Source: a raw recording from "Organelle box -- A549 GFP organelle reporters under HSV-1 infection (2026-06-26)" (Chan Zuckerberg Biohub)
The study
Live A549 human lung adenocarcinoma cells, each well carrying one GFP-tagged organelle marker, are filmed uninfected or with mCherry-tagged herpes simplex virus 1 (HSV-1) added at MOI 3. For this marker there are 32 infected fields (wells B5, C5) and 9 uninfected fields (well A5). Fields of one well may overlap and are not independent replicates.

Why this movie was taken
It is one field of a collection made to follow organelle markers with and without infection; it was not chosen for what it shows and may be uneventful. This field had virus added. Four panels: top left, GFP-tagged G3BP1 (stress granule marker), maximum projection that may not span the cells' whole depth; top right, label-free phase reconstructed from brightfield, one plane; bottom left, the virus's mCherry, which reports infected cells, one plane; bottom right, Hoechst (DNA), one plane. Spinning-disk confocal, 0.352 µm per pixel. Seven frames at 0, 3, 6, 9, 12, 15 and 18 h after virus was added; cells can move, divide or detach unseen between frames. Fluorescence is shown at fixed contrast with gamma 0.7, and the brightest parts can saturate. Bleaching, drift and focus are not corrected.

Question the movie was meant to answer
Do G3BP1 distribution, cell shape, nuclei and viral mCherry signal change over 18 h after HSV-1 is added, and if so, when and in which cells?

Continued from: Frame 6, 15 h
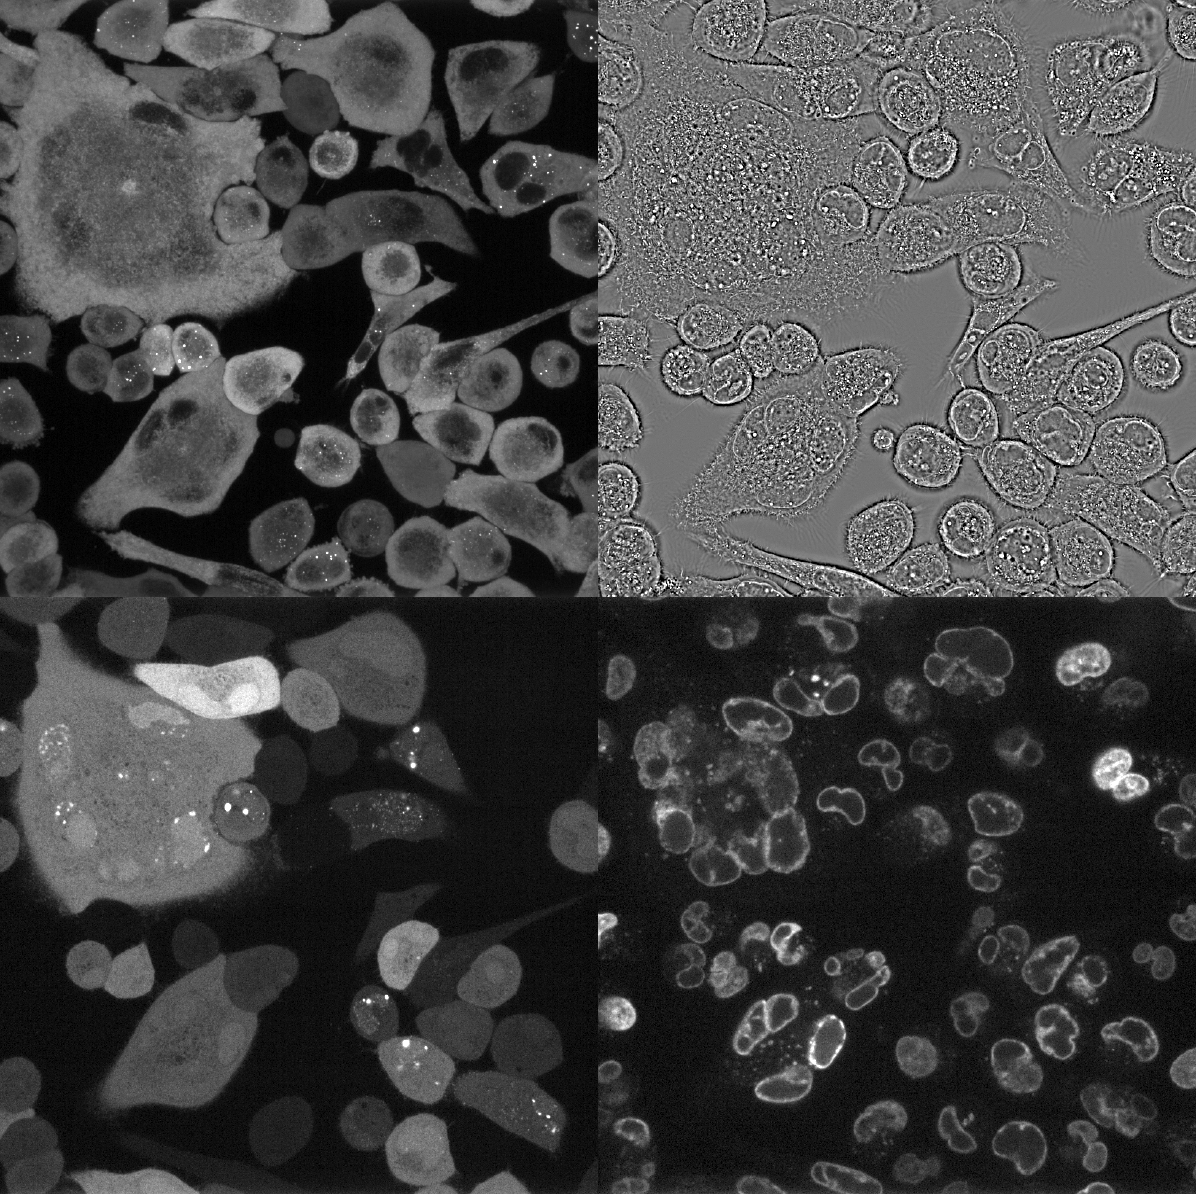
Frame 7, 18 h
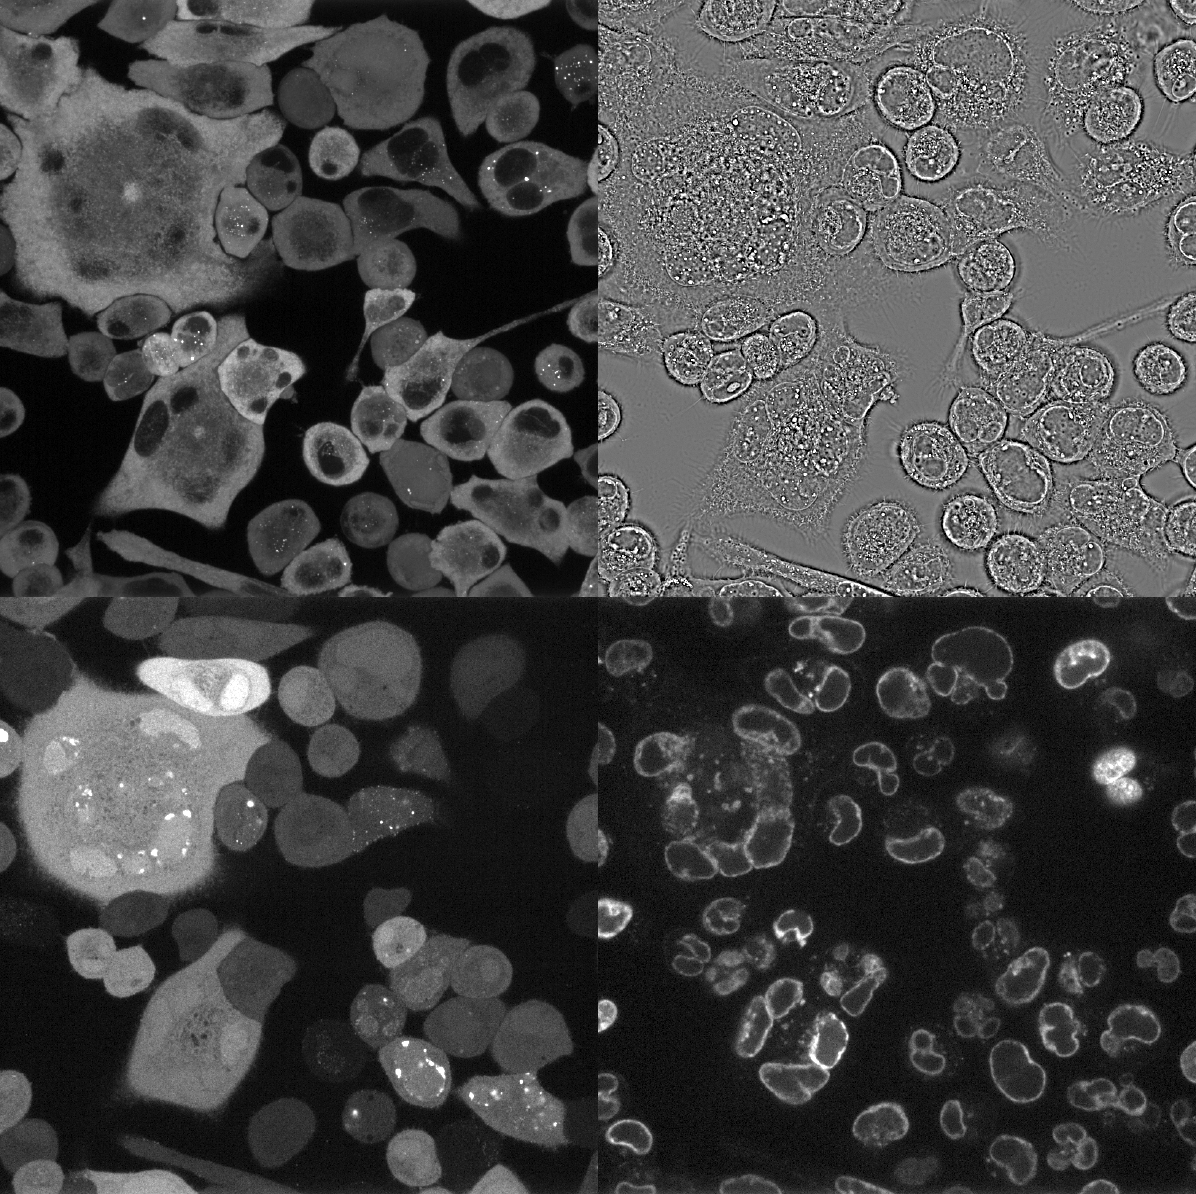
Infection is now widespread, with mCherry over about nine-tenths of the cell area, although cells are still at different stages. The syncytium has rounded in from its upper corner, exposing a separate, dim mCherry cell there. Its mCherry nuclei remain, and the bright puncta seen at 15 h persist beside and between them, perhaps assembly sites or aggregates. The spread cell below has brightened and gained a central G3BP1 spot like the syncytium's, with nuclei around it; these may mark pooled centrosomal or Golgi regions. Hollow nuclei now make up about two-thirds of those measured.

The large cell with the giant hollow nucleus has rounded. Its G3BP1 is dimmer and no longer clearly excludes that nucleus, suggesting nuclear entry or cytoplasm overlying it in projection. Other rounded cells look the same, but the brightest cell still excludes G3BP1 from its nuclei.

A cell near the right edge offers a contrast: it keeps G3BP1 foci and a pair of bright, Hoechst-filled nuclei while its mCherry is only just above background for the first time. However, the round cell right of the spread cell lost most foci while its mCherry was barely detectable, and foci persist in some weakly positive cells. Foci remain densest where mCherry is absent, yet cell by cell their loss tracks viral expression only loosely.

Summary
HSV-1 takes over the nucleus to transcribe and copy its DNA, while infected cells can sense the virus and halt translation, which gathers G3BP1 and mRNAs into stress granules. At 0–3 h, G3BP1 was mostly dispersed, mCherry was absent and a few cells were apparently dying. By 6 h, two cells carried weak mCherry, while G3BP1 foci had appeared mostly in mCherry-negative cells and the sheet was pulling apart. Between 6 and 9 h, cells at upper left apparently fused into a syncytium of about ten nuclei; by 12 h a second, smaller fusion had probably followed below it.

mCherry covered about a quarter of the cell area at 9 h, half at 12 h and nine-tenths at 18 h. It concentrated in nuclei whose Hoechst had been pushed to the rim, from 9–12 h in one compact cell and by 15 h in the syncytium, probably in replication compartments (chromatin marginalization is known in HSV-1, PMC5378911). By 18 h many cells were rounded, yet spread cells remained. Viral expression was thus strongly asynchronous, despite an MOI at which most cells should receive virus. Release of new virus was not visible.

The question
Yes, all four change; the G3BP1 link to viral expression is the weakest. Viral mCherry clearly rises, from two cells at 6 h to most of the field at 18 h. Nuclei hollow out from 9 h. By 12 h this affects about 60% of mCherry-positive cells' nuclei and few negative ones, although some were dim inside before their mCherry appeared; no measured nucleus is hollow in two uninfected fields. Cells separate and round from 6 h, including many without mCherry, whereas uninfected cells stay spread, divide and close gaps. Virus addition therefore probably causes the rounding, though the uninfected fields began sparser and come from another well.

G3BP1 forms foci by 6 h, brighter by 9 h, mainly in mCherry-negative cells; strong foci stay few and steady in uninfected fields. The syncytium and brightest cells lack clear foci. Exceptions at 15 and 18 h, and no consistent gradient with mCherry in two other infected fields, make suppression only suggestive. Other work found no stress granule accumulation with HSV-1 strains F and KOS (PMC4810271). Diffuse G3BP1 dims by about 40%, against 6% or less in uninfected fields, so bleaching does not explain it; lost synthesis or altered cell shape might.

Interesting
1. The syncytium arranges its nuclei around a central G3BP1 spot (15–18 h), and the spread cell below shows a similar spot at 18 h. Pooled centrosomes may gather G3BP1 or simply thicken cytoplasm there. The spot is clear, its identity a guess; pericentrin and Golgi staining with z-stacks would test it.

2. mCherry puncta and diffuse mCherry are partly uncoupled: at 15 h some cells have many puncta over weak diffuse signal, others the reverse. Puncta could be assembly sites, aggregates or virus taken up. The pattern is fairly certain, the cause is not; capsid and glycoprotein staining, frequent imaging and blocking viral DNA replication would help.

3. One cell near the right edge keeps G3BP1 foci and two bright, Hoechst-filled nuclei from 6 to 18 h, with no mCherry until a trace at 18 h. It may have been infected late or slowed the virus, possibly through PKR. I have low confidence in the mechanism; ICP4 and phospho-eIF2α staining, then PKR knockout, would test it.

